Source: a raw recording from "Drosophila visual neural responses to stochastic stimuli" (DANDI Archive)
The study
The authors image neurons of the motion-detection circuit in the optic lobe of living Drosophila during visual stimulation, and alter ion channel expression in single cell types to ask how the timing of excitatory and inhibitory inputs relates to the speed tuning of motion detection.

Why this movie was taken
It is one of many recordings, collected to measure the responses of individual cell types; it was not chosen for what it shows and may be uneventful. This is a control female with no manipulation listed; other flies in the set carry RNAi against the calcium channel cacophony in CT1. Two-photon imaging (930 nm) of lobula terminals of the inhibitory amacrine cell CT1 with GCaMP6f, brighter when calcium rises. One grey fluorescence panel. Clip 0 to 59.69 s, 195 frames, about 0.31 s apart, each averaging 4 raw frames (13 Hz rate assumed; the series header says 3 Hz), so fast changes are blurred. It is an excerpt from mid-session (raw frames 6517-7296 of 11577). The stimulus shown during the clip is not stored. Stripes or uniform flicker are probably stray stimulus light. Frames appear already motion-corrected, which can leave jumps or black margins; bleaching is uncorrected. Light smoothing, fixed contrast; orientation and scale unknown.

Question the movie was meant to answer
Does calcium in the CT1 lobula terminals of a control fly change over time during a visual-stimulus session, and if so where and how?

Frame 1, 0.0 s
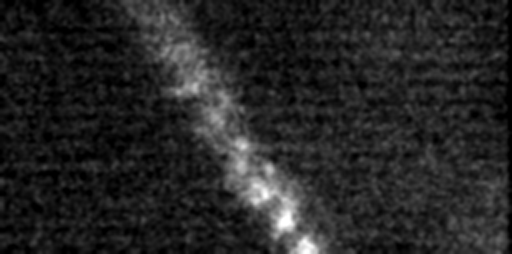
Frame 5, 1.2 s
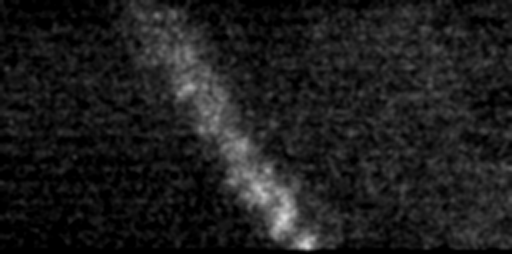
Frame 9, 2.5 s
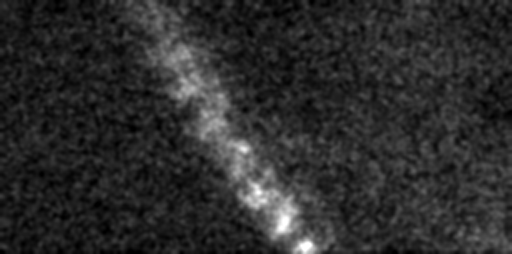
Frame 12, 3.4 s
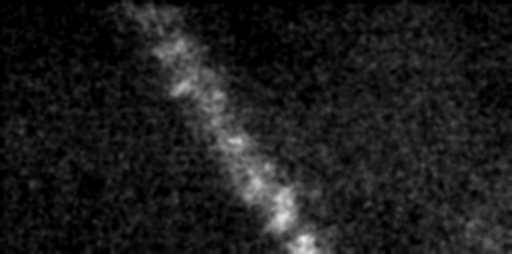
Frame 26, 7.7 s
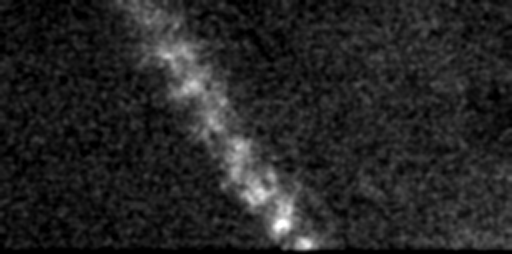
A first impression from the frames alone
Fine background stripes recur about every 10 s and may preserve stimulus epochs, with several layer-wide lows falling near them. In the sheets, fine horizontal stripes are clear at 0.0, 6.8-10.2, 16.9-19.4, 27.1-30.5, 39.1-40.6, 49.2-51.1 and faintly 59.7 s. Frames between them tend to show broad bands or uniform light and dark (13.5-15.1, 23.4-24.0, 43.7-44.0, 56.0 s). Stray display light on a raster scan would give different patterns for different flicker rates, so this may be a partial record of the missing stimulus. The measured layer lows at 10.5, 20.3, 30.2 and 39.7 s are also roughly 10 s apart and lie in or just after striped stretches; a second loose series is 4.0, 13.2, 23.1, 34.2, 42.5 and 52.9 s. The notes tested background brightness but not its spatial pattern. The stripes are seen; the link to stimulus epochs and to calcium is inference, and with this many lows some spacing could be chance.

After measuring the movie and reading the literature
Stray screen light preserves the missing stimulus timetable
Faint background stripes in this fly-brain movie switch on and off about every 5 seconds, on one timetable shared by five of the six flies examined; they are probably screen light leaking into the microscope and marking when the stimulus changed, but in this fly the nerve terminals' calcium does not measurably follow the switches.

Two tests come first. The full-session coherence and comparison with stimulus logs cannot be run here. The test linking stripes to layer calcium was run in the clips and came out against the link: 0 of 6 flies, p=0.61 in this one.

What holds is a timetable. In tissue without terminals, frames alternate between fine stripes with steady mean brightness and unstriped frames whose brightness drifts and jumps. Each state lasts about 5 s, and a square wave of 10.15 s classifies 97% of 195 frames. The first reader saw this by eye and was right.

The pattern is the same on both sides of the layer, so it is not local biology. The pitch converts to about 181 Hz, assuming 128 lines at 13 Hz, close to the 180 Hz projector update in a paper I recall as the same group's. The stripe phase does not advance steadily between frames, so the frequency is unconfirmed. Screen light leaking into the detector is the simplest source; which state was the stimulus is inferred.

Four of five further movies show the alternation. Counted from the first raw frame, five of six flies obey one clock of about 131.7 raw frames (p=0.0004). A clock learned from four flies predicts the fifth in 79-95% of frames, though the clips come from different parts of the session. One control shows no stripes. Frame averaging, registration or excerpting would not make such a shared clock.

The second half of the claim is not supported in this fly. The two series of lows sit in opposite states. Average layer calcium does not differ (p=0.71), and none of twelve segments does. Clustering reaches p about 0.01-0.02 at two of six thresholds. Power is low: an injected 15% response was found half the time. The lows look like ordinary 5-10 s fluctuations that sometimes align.

Aligned to the clock, RNAi flies have higher calcium in flicker in 15 of 17 cycles, controls in 8 of 16. But the genotype difference is not significant (p=0.088 by shift, 0.20 by permutation), two flies carry it and one control does the same. It is a lead only.

The source paper could not be opened. The nearest paper I opened filters out projector bleedthrough as a nuisance. The result is an artefact, useful because it restores probable stimulus epochs to unlabelled recordings.

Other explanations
1. Electrical pickup or line noise. For: regular stripes; exact frequency unconfirmed. Against: it would not switch on one clock in five flies. About 3%.
2. The striped state is itself a visual stimulus. For: no log. Against: constant mean light, pitch near 181 Hz. About 8%. The timetable would stand.
3. Motion-correction artefact. Against: layer signal does not follow image shift (r 0.04, -0.07); bottom margins in 10% of striped and 15% of flicker frames. Under 1%.
4. Layer lows caused by epoch switches. For: reader's 10 s spacing; clustering p 0.01-0.02 at two thresholds. Against: four other thresholds, mean difference, lagged correlation, segments and cycle count all null. About 10-15%.
5. Lows are ongoing or stimulus-noise-driven fluctuations (spectral peaks at 5, 6, 10 s) that align by chance. For: these nulls. Against: low power; an injected 15% response was detected 49% of the time, 5% only 12%. Best for the lows.
6. Layer follows momentary flicker rather than epoch identity. Far-background correlation is at most 0.27, at lag -1, which suggests shared fluorescence. Not resolved at 0.31 s.

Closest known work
Nearest opened: PMC9651947 (passages), LightCrafter with a 482/18 nm filter 'to limit bleedthrough into our green PMT channel', stimulus timing from a photodiode. Same: the leak is a recognised problem. Differs: it is suppressed, not used to recover timing.
PMC6884396 (opened, passages): Lightcrafter updated at 180 Hz in a fly behaviour rig. Same: rate close to the stripe pitch. Differs: no imaging.
PMC8371135 (opened, passages): CT1, Tm2 and Tm9 carry ON information to T5; ternary white noise (for Tm9). Differs: known stimulus, no leak clock in the passages read.
PMC7864920 (opened, keyword search without match; abstract): refraction artefacts in zebrafish tanks, a different problem.
Left as new: only the recovered timetable for these files. Only openly licensed text was searched and the budget ran out.

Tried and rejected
Genotype difference: not significant. Per-fly lagged tests: 0 of 6. Other per-fly tests mixed: 15983287 p=0.032 and delayed p=0.000, 15982300 p=0.004 and delayed p=0.076, but fundamental amplitude p=0.18 and 0.40; 15983308 amplitude p=0.026 but effect 0.1%. Lows in 15983013 also cluster at p=0.024 and 0.038 at two thresholds, not at four others. Constant stripe-phase advance: not found. Repeated noise sequence: main 0.01, -0.04, 0.04, 0.10. Flicker-to-layer correlation: contaminated by shared fluorescence; far dark pixels gave no clear delayed response in the main fly. Full 11577-frame coherence and stimulus logs: cannot be run here.

